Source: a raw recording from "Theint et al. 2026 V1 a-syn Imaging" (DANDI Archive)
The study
Thy1-jRGECO1a mice were injected in primary visual cortex (V1) with alpha-synuclein pre-formed fibrils, which seed aggregates, or a control solution, then imaged awake through a cranial window over the following months.

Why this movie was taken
It is one of many recordings of activity during visual stimulation, not chosen for what it shows, and may be uneventful. It shows upper-layer V1 of an awake, head-fixed mouse 5 months after injection; which injection is not stated. Two-photon imaging of jRGECO1a, a red calcium indicator that brightens when neurons and their processes fire; aggregates are not reported. Left: fluorescence. Right: dF/F of the same field against each pixel's 30th percentile in this clip, black 0% to white +60%; faint flickering grain is photon noise. By protocol, gratings in one of 8 directions were shown to the opposite eye for 1 s, with 3 s of gray between; onsets and directions are not in the file. The clip is raw frames 368-967 of 1500 (10 Hz), 4 averaged per frame (0.4 s), 0-59.6 s, 150 frames, so brief events are blurred. Pixels 1.1 µm. Frames were rigidly aligned, cropped and smoothed; motion in depth and bleaching are uncorrected. The view may be rotated or mirrored.

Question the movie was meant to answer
What activity, if any, do neurons and processes in this V1 field show while gratings are presented, and where and when?

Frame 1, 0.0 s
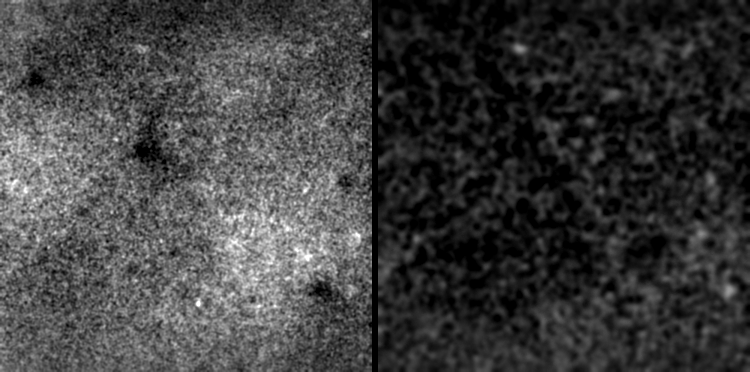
This is the upper-layer circuit of mouse V1, where thalamic and local excitatory inputs converge on pyramidal cells whose dendrites and axons interweave as neuropil. Spikes open voltage-gated calcium channels, and synaptic input adds calcium through NMDA receptors; jRGECO1a, driven by Thy1 mainly in excitatory neurons, binds that calcium, brightens quickly and fades quickly. In V1 of such mice its half-decay after a grating response is about 0.11-0.18 s (PMC6181368), so a signal can come and go between averaged frames. In healthy mouse V1, many such neurons prefer particular grating directions, so each stimulus should recruit a sparse, changing subset. In other work, cortex seeded with alpha-synuclein fibrils became more spontaneously active and more synchronous (PMC8643497), which is why activity was sampled months after injection; this animal's treatment is unknown.

At this moment the neuropil is slightly above rest, with calcium raised mainly along one side, and no cell body stands out clearly. Indicator fills a diffuse meshwork of neuropil with a few compact bright points. The unlabelled dark gaps are probably blood vessels. In dF/F, only a few small spots rise modestly above the grain, consistent with weak calcium in single structures, though one frame cannot separate them from noise. Nothing yet identifies a visual response.

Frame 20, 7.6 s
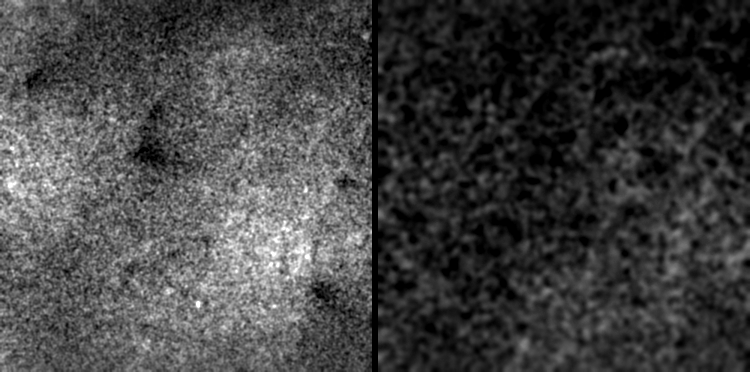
The neuropil rises and falls over these seconds, and its rises favour the same part of the field. Calcium signal sinks almost to baseline by 1.2 s, lifts weakly around 2.0-2.8 s, then builds to a broad peak at 4.0 s, about 10% above rest and strongest in the indicator-rich neuropil farther from the largest probable vessel gap. It falls again, below rest at 5.6 s, and by 7.6 s is climbing once more in the same region. Many dendrites and axons receiving or carrying input at once could produce such a diffuse, roughly one-second signal. Two rises nearly one 4 s grating cycle apart, in the same region, suggest shared visual input, but two are too few to settle it; arousal or running could also recruit neuropil widely.

The small spots at 0.0 s do not persist. A few compact structures brighten around 3.2 s, including one at a corner of the field, and a different one at 4.0 s, so single cells or processes fire briefly around the rise. One steadily bright point shows no dF/F change of its own, so it reports resting fluorescence rather than firing.

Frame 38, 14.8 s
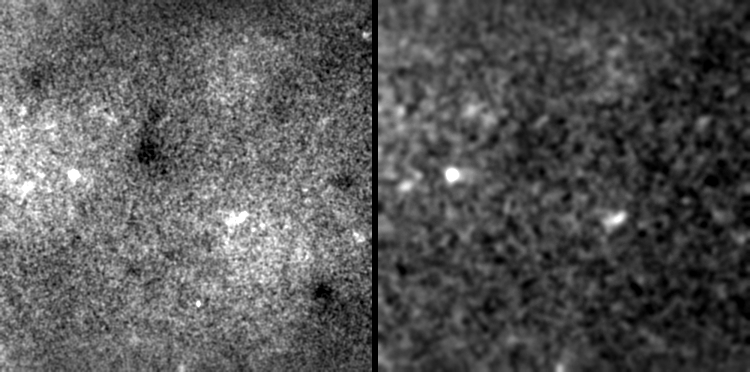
The field now shows its clearest visual-type activity so far: a broad neuropil rise with discrete, strong calcium signals within it. Neuropil first peaks at 8.0 s, again in the indicator-rich region farther from the largest gap, and is near rest at 8.8 and 10.0 s. It rises from 10.8 to 11.6 s, this time starting around the largest gap and ending on the other side, falls by 12.4 and 13.6 s, and is highest now, about 13% above rest and strongest around the largest gap. With 4.0 s, these rises come 3-4 s apart and differ in where they are strongest, as expected if successive gratings of different direction drive different inputs; unknown onsets keep this an inference.

At 11.2 s two neighbouring spots light up in the far indicator-rich neuropil, along with the corner structure already seen at 3.2 s. One neighbour stays raised, unevenly, through 13.6 s, outlasting the field-wide signal, perhaps through continued firing. The other is dark between rises but brightens again now, more strongly. Across the largest gap a compact, soma-sized structure (roughly 12-17 µm) joins it, with weaker signals nearby. Different cells are therefore probably recruited on successive cycles, as direction preference would predict.

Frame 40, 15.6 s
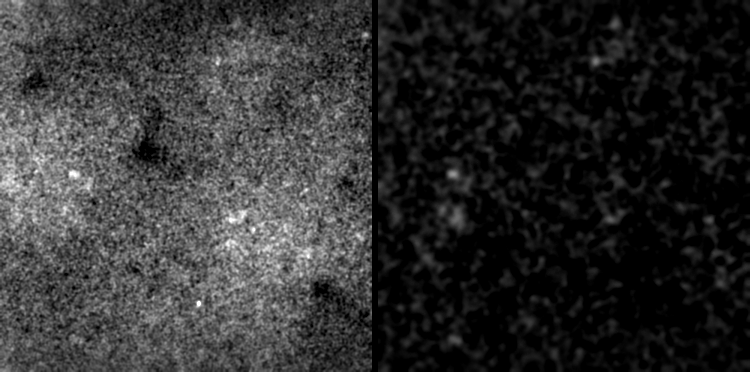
The circuit is returning to rest after the response, with calcium clearing from neuropil and single structures on different schedules. Neuropil signal is only somewhat lower at 15.2 s, and still strongest around the largest gap, then drops to rest across the field by 15.6 s. Pumps and exchangers probably remove calcium from thin processes once synaptic drive stops, and jRGECO1a, with a half-decay near 0.15 s in these mice (PMC6181368), can follow such a fall within one averaged frame.

The spot in the far indicator-rich neuropil is fading at 15.2 s and faint by 15.6 s, whereas the soma-sized structure across the gap stays at the top of the dF/F scale at 15.2 s and still keeps up to about half that signal now. It may have fired longer, or simply started from a larger calcium load; a saturated scale cannot separate these. A weak, diffuse patch appears beside it, too faint to call a second cell's response.

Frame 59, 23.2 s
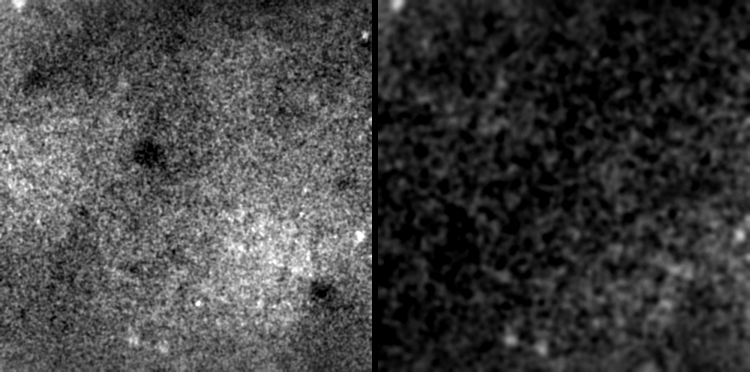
The circuit goes through several activations, each drawing in a different set of discrete structures. Neuropil calcium lifts in one half of the field at 16.8 s and then more widely, peaking at 18.4-18.8 s about 8% above rest. It collapses to its lowest level yet at 20.4 s, 11% below the resting reference, flickers up for a single averaged frame at 21.2 s, sinks again and is rising now, most strongly in the indicator-rich neuropil farther from the largest gap. The peaks near 18.8 s and now fit the suspected 4 s grating cycle; the flicker at 21.2 s does not, so spontaneous or arousal-linked input also contributes.

At 18.0 s a structure at the field's edge and one in the neuropil brighten, and both fade by 19.2 s. A soma-sized structure beside the steady resting point becomes active at 18.4 s, is strongest at 18.8 s and is still bright at 19.6 s, when the neuropil around it has fallen silent, so its calcium does not simply follow the field. From 22.8 s the corner structure and a spot near the field's lower margin brighten, and now a structure at the opposite edge joins them. They are probably cells with different tuning.

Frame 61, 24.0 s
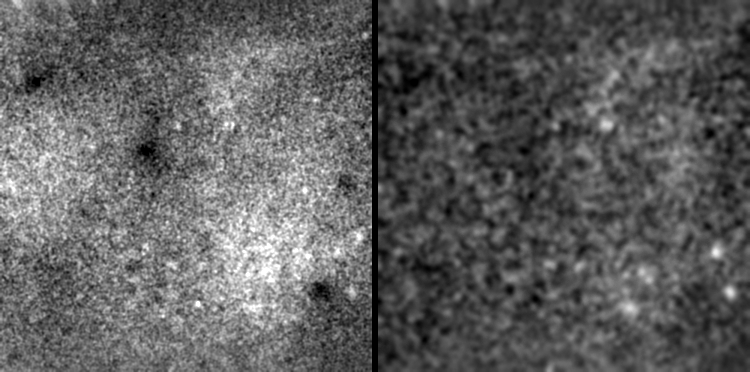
The local circuit moves into its broadest activation so far, with neuropil calcium climbing across the whole field to about 16% above rest by 24.0 s. The rise is stepwise: the indicator-rich neuropil farther from the largest gap leads at 23.2 s, the signal evens out across the field at 23.6 s, and then most of the neuropil brightens with several compact spots, a cluster of them around that far indicator-rich region and others away from it. Shared synaptic drive, perhaps from a grating, could raise many thin processes while a few dendrites or cells fire strongly. The timing fits the late part of the suspected 4 s cycle, as the peaks at 4.0 and 8.0 s did, and the same region is again the strongest.

The corner structure and the others active at 23.2 s lose most of their signal in the next step or two while new structures brighten. With a half-decay near 0.15 s for jRGECO1a in these mice (PMC6181368), such quick turnover is what brief firing in one set of cells, followed by firing in another, would look like.

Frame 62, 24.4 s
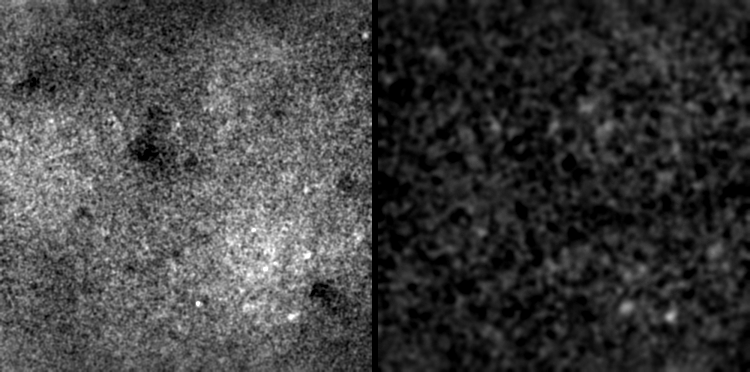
The broad neuropil elevation falls by about two thirds within one 0.4 s step, leaving the circuit modestly above rest with a few compact structures still active. One of the spots bright at 24.0 s, in the far indicator-rich neuropil, stays clearly raised, though dimmer, perhaps a dendrite or cell still clearing a larger calcium load. The two strongest spots, beside the smaller probable vessel gap, fade to a trace or vanish, while a new spot brightens on the gap's near side, probably from fresh firing.

So quick a fall is compatible with calcium leaving thin processes once shared drive stops, because jRGECO1a in these mice halves in roughly 0.11-0.18 s (PMC6181368). The resting structure of the tissue stays as sharp as at other times while the signal rises and falls, so a depth shift is not the favoured explanation. The brightest moment still lasts only about one averaged frame, so a brief arousal-linked or spontaneous volley may have added to any response to the 1 s grating.

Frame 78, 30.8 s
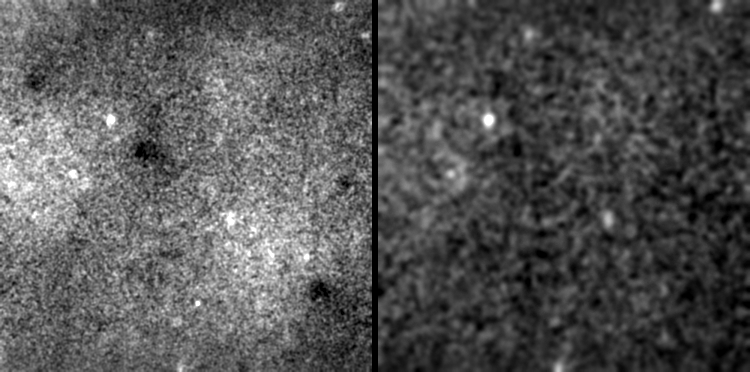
After several smaller activations, a broad neuropil rise and strong compact calcium signals appear together by 30.8 s, and they involve structures already seen 16 s earlier. At 25.2 s neuropil lifts across the field, about 10% above rest, with four or more spots; this falls between expected grating responses and may be spontaneous. One of these spots, near the field's lower margin, stays bright through 26.0 s. At 26.8-27.2 s neuropil rises mainly in the half holding the largest gap, with a spot near the same margin that was also active at 10.8 s. The field is near rest at 27.6 s and shows another broad, off-cycle lift at 29.2 s.

From 30.4 s the half around the largest gap rises most. By 30.8 s a soma-sized structure next to that gap reaches the top of the scale. The soma-sized structure that was strongest at 14.8 s, the spot in the far indicator-rich neuropil and one at the field's margin brighten too. All four were raised at 14.8 s, and the field-wide pattern matches as well. Repetition after four 4 s cycles is hard to explain by chance firing or tissue movement, and suggests that gratings drive these cells and their inputs, with the same or an opposite direction shown both times.

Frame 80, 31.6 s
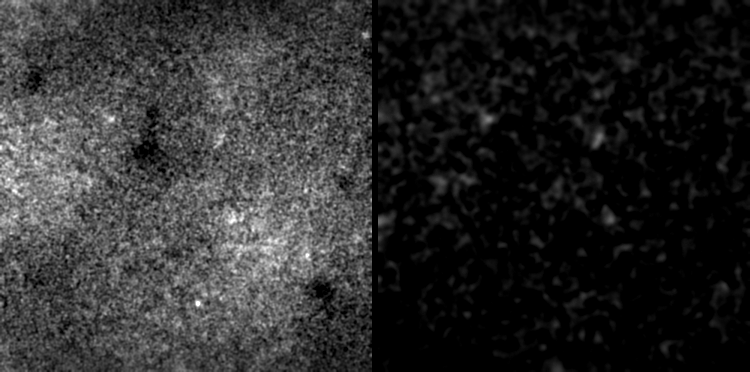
The circuit returns to rest in two steps, as calcium signal leaves the neuropil at different times in different places. By 31.2 s the half of the field farther from the strongest spot has already dimmed, while the half holding that spot, which had risen most, stays raised. By 31.6 s both are at or below rest. The same half also outlasted the other at 15.2 s, so synaptic drive probably lasts longer there for this stimulus.

The strongest structure, beside the largest gap, stays at the top of the scale through 31.2 s and then falls to a weak remnant, while its weaker soma-sized neighbour is lost a step earlier. The spot in the far indicator-rich neuropil also holds at 31.2 s before fading. These two outlast much of the neuropil around them, as expected if a few cells fired longer or took in more calcium. The strongest structure's final drop, by more than half in 0.4 s, is within what jRGECO1a can follow in these mice, where its half-decay is near 0.15 s (PMC6181368).

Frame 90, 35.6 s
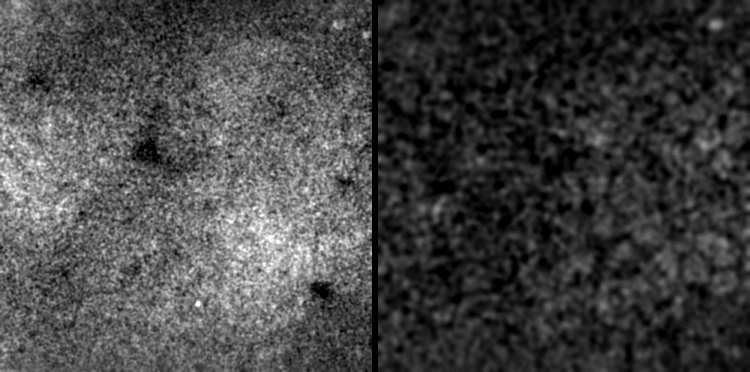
A few structures carry strong calcium while the surrounding neuropil is nearly silent, and a broad neuropil rise follows only at 35.6 s. The neuropil falls below rest at 32.0 s and stays low through 32.8 s. At 33.6 s the corner structure reaches the top of the dF/F scale, with a smaller neighbour along the same edge and a compact spot near the steady resting point. The spot is still bright at 34.0 s and largely gone by 34.4 s, but the corner structure stays raised through 34.8 s, as expected if a cell fired in a burst or several bursts and then cleared its calcium. The corner structure had also fired at 11.2 and 23.2 s, with the neuropil; now it fires almost alone and between suspected grating responses, so this event may be spontaneous.

By 35.6 s the corner is quiet, while neuropil rises about 7% above rest, most in the half with the far indicator-rich region, with a new spot near the edge. That is the region that led the rise peaking at 4.0 s, eight cycles earlier, so timing and place both fit grating-driven input.

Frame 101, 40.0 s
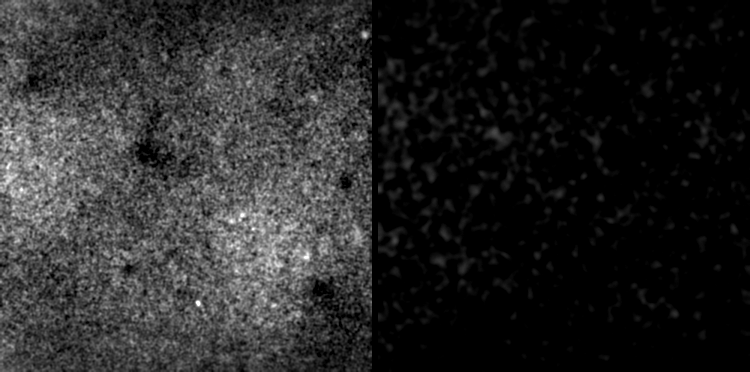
The circuit passes through about four seconds of modest, uneven activity and then drops below its usual resting level by 40.0 s. Neuropil calcium peaks at 36.0 s, about 9% above rest, eases at 36.4 s, lifts again at 36.8-37.2 and 38.4 s, and partly fades by 39.2 s. One neuropil patch stays slightly raised from 36.4 s and holds two spots, clearest at 36.8-37.2 s. A spot in the far indicator-rich neuropil lasts from 37.6 to 38.4 s and gains a neighbour; these are perhaps a few dendrites or cells firing locally. Near the expected time, 39.2 s, the rise is weak and mainly in that far region, so the response to this grating is small at best, as can happen when the direction suits few local cells or arousal is low.

The spot near the corner is active at 35.6-36.0 s and again at 36.8-37.2 s, fades between and after, and reappears at 39.6 s, as a cell firing in separate bursts would. The final low reaches the whole field and is deepest away from the largest gap; lower ongoing input could explain it, but nothing here shows active suppression.

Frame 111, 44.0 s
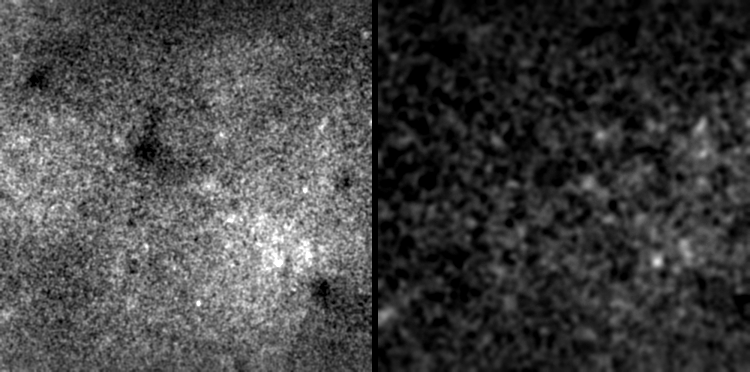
Two compact structures become strongly active in the far indicator-rich neuropil while the tissue around them stays quiet, between two broader neuropil rises. The field first sinks further, to about 11% below the resting reference at 40.8 s, with almost no signal. Neuropil then lifts across the field at 41.6-42.0 s, too early for the suspected grating cycle.

By 42.8 s neuropil around the two structures is near baseline, yet both are bright. One strengthens at 43.2 s and lasts to 43.6 s as the other weakens, so their calcium does not follow one shared change; they are probably cells, or dendrites of different cells, firing at different times. Both were also active near 10.8-11.2 s, eight 4 s cycles earlier, which is the time in which all eight directions could be shown once. Their firing is therefore probably driven by the grating.

By 44.0 s the first of these signals has largely gone, and a spot at or just beside the weakened structure brightens as neuropil rises, most in that half, perhaps as more input arrives late in the response.

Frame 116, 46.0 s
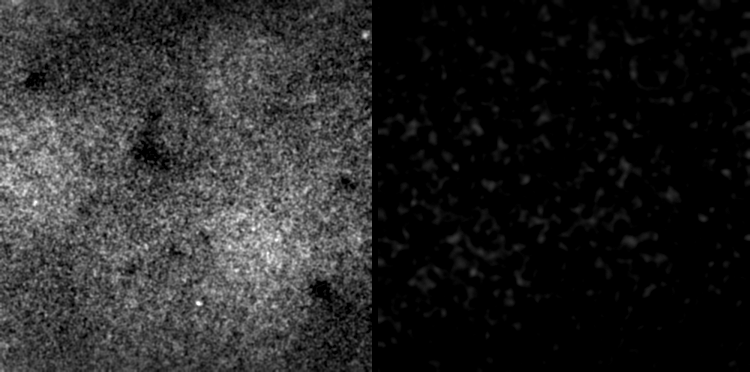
Two neighbouring structures beside the largest probable vessel gap carry strong calcium one after the other, within a brief neuropil rise, before the circuit drops below rest. The rise at 44.0 s first collapses within 0.4 s, leaving a faint patch near mid-field. Neuropil then recovers slightly and lifts across the field at 45.2 s, about 7% above rest, when the structure farther from the gap is brightest. By 45.6 s that structure has halved while the one bordering the gap strengthens as neuropil falls. Their opposite changes argue against shared brightening; they are probably two cells, or dendrites of two cells, firing in turn. This falls between suspected grating responses, so it may be spontaneous.

Both are lost by 46.0 s, when the field is about 5% below the resting reference. With a half-decay near 0.15 s for jRGECO1a in these mice (PMC6181368), that loss needs no more than an end of firing. The tissue's resting structure is unchanged through these steps, so the exchange is unlikely to be a tilt through focus.

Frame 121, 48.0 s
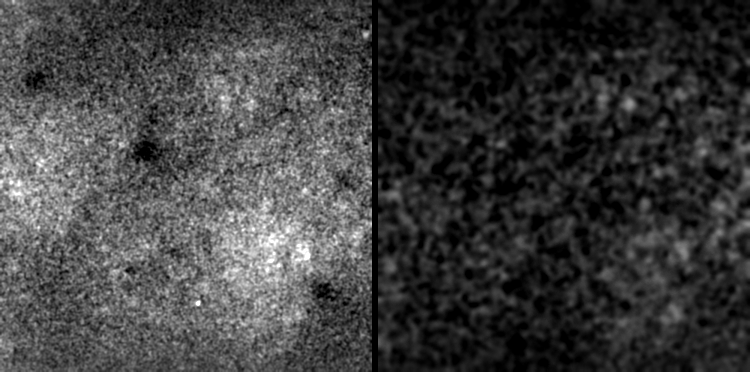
Calcium activity again takes the pattern seen at 14.8 and 30.8 s, which points to a grating-driven response. At 46.8 s neuropil rises mainly in the half around the largest gap. The soma-sized structure there that was active at both earlier times brightens strongly, with a weaker signal in its gap-side neighbour. The structure in the far indicator-rich neuropil brightens by 46.4 s, is strongest at 46.8 s and is fading at 47.2 s, while the neuropil beside it stays near baseline. Three appearances of the same cells and the same neuropil region, 16 s apart, are what orientation-tuned cells would do if opposite directions of one orientation were shown four cycles apart; the order of directions is not recorded.

The response is smaller than before, about 5% above rest across the field, so its strength varies from trial to trial, perhaps with arousal. The soma-sized structure is lost by the next step, a normal speed for this indicator after brief firing. By 47.6 s signal is lower and even, and by 48.0 s the opposite half lifts slightly with a few weak spots, so input reaches different patches at different times.

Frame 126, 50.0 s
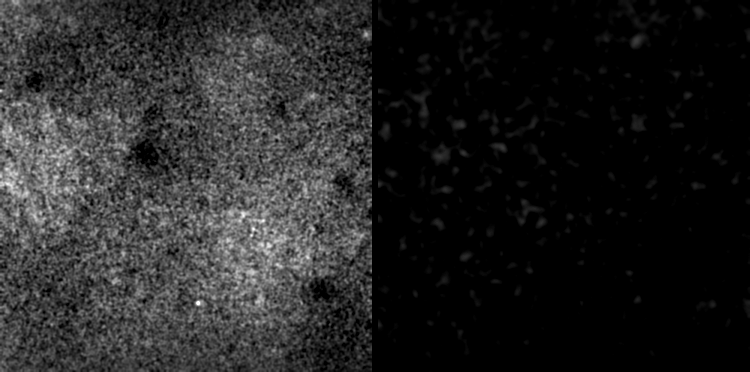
Two compact structures fire briefly one after the other against neuropil that is sinking to rest, so local activity continues without a shared response. A structure near a smaller probable vessel gap, only weakly raised at 48.0 s, reaches the top of the dF/F scale at 48.4 s even as the surrounding neuropil falls, then is nearly lost by 48.8 s. A brief burst followed by clearance would look like this, because jRGECO1a in these mice halves in roughly 0.15 s (PMC6181368).

At 48.8 s the structure bordering the largest gap, which had also fired at 45.6 s, brightens. It dims by 49.2 s and is nearly gone by 49.6 s, a decay that fits calcium being cleared from a cell or dendrite after a short burst. A weaker spot in the far indicator-rich neuropil appears with it. These two events fall just after or between suspected grating responses, so they may be spontaneous.

By 50.0 s almost no signal remains, least in one half, and the field is about 6% below the resting reference. The low marks little shared input, not demonstrated suppression.

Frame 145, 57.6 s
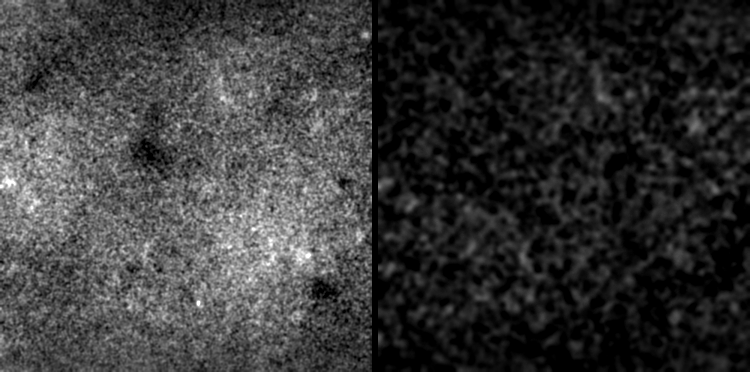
The circuit alternates between near silence and brief activations, and one compact, roughly soma-sized structure beside the steady resting point becomes active twice. It brightens at 50.8 s with a neuropil lift of about 6%, stays strong through 51.6 s, is silent by 52.4 s and brightens again at 53.6 s, so it is probably a cell that fired in two separate bursts. The first burst comes 32 s, or eight grating cycles, after it fired at 18.4-19.6 s, as expected if the same direction returned.

At 53.6 s neuropil rises across the field, and several other structures join, including a close pair and one in the far neuropil, as if shared input recruited a small group. This falls between expected grating times and may be spontaneous or arousal-linked. All are quiet by 55.2 s. At 55.6-56.0 s neuropil lifts again, mainly in the far indicator-rich half that also led at 8.0 and 23.2 s, so a response does appear near the expected time. Signal then drops to about 9% below the resting reference at 56.4 s. A faint lift at 57.6 s brings no strong spot.

The 50.8 and 56.0 s events fit the grating cycle in both time and place; the 53.6 s event shows that strong activity also occurs off the cycle.

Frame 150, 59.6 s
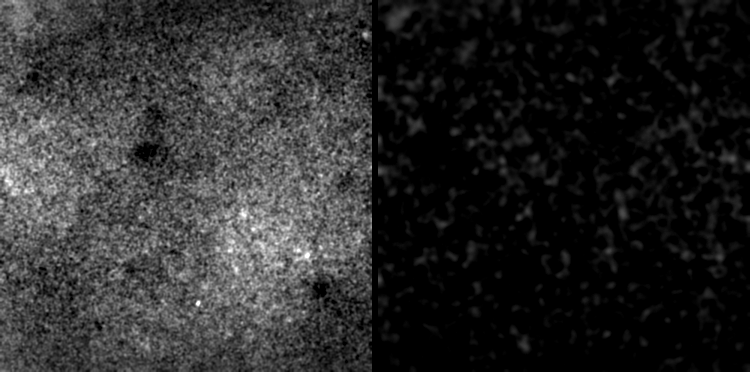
The circuit ends the clip with one more modest, patterned activation, led by a compact structure near the field's edge. That structure appears at 58.4 s, is strongest at 58.8 s, and fades through 59.2 s to a trace at 59.6 s, as a cell or thick dendrite would after a short burst. It had also fired at 10.8-11.6 and 26.4-27.6 s, and weakly at 42.8 s, each about 16 s apart.

Neuropil lifts at 58.8 s, mainly in the half around the largest gap, and retreats by 59.6 s. The lift is only about 4% above rest, but its pattern across the field resembles the one at 26.8 s, so its place and timing, more than its size, mark it as a probable grating response.

Across the minute, the pattern of activity recurs at multiples of 4 s and best after 32 s, the time needed to show eight directions, with some of the same structures returning after 16 or 32 s. This points to grating drive of neuropil and a sparse set of tuned cells, mixed with spontaneous bursts and broad off-cycle rises. Onsets and directions are not recorded, so tuning cannot be assigned, and nothing here identifies the injection.

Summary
In upper-layer V1, thalamic and cortical inputs drive pyramidal cells and their dendrites and axons. Calcium entering during spikes and synaptic input brightens jRGECO1a, which halves in about 0.11-0.18 s in these mice (PMC6181368). Over the minute, neuropil rose briefly and often, by about 4-16%, including near 4.0, 8.0, 11.6, 14.8, 18.8, 24.0, 25.2, 27.2, 29.2, 30.8, 36.0, 44.0, 45.2, 50.8, 53.6 and 56.0 s. Sparse structures, many about 10-13 µm across and so probably cell bodies, fired with these rises (14.8, 30.8, 53.6 s) or while neuropil was quiet (33.6, 42.8, 48.8 s). Which part of the field rose, and which structures fired, recurred on a 4 s rhythm. Signal was lowest near 20.4 and 40.8 s, about 11% below rest. Sharp resting points kept the same brightness and width in bright and dim frames, so depth shifts are not the main source of the rises, though a small shift in any one frame cannot be excluded. The lows do not show active suppression.

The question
The movie answers this largely. Neuropil and scattered cells show activity whose pattern across the field recurs at multiples of 4 s, the protocol's grating cycle, far above time-shuffled data. Recurrence is strongest at 32 s, when eight directions would have been shown, and next at 16 s. Responses fall about 2.4-4.2 s into each 4 s period of the clip. The half around the largest gap and one soma-sized structure there respond at 14.8, 30.8 and 46.8 s; a structure near the edge at 10.8, 26.8, 42.8 (weakly) and 58.8 s; one beside the steady point at 18.8 and 50.8 s. The far indicator-rich region leads near 4.0, 8.0, 24.0, 36.0 and 56.0 s. This points to grating-driven, probably orientation-tuned responses. The overall brightness alone is not rhythmic, because strong rises also come off the cycle (25.2, 29.2, 45.2, 53.6 s). Onsets and directions are not in the file, so tuning cannot be assigned, and no treatment effect can be inferred.

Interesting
1. The same structures returned after 16 s (14.8, 30.8, 46.8 s). If directions were shown in a fixed order of 45° steps, 16 s separates opposite directions of one orientation, so these would be orientation-tuned, weakly direction-selective cells. I am fairly sure of the recurrence, less of the order. The stimulus log would test it.

2. The two halves of the field preferred different cycles (14.8 against 24.0 and 56.0 s). Neuropil in mouse V1 does respond reliably to gratings (PMC5519560); here patches may differ in orientation or retinotopic input. I am moderately sure the difference is neural, because it recurs with the cycle. Repeated trials with known directions would map it.

3. Single structures sometimes fired strongly off the cycle with little neuropil signal (33.6, 48.8 s). These could be spontaneous bursts; cortex seeded with alpha-synuclein fibrils has shown more of them (PMC8643497), but this animal's injection is unknown. Counting such events in known control and fibril mice would test this.

4. One compact point stayed bright with no dF/F change of its own (31.6, 46.0, 59.6 s). jRGECO1a accumulates in lysosomes in these lines (PMC6181368), so that is likely; lipofuscin or a silent process are alternatives. Lysosomal or synuclein staining at the same site could test it.

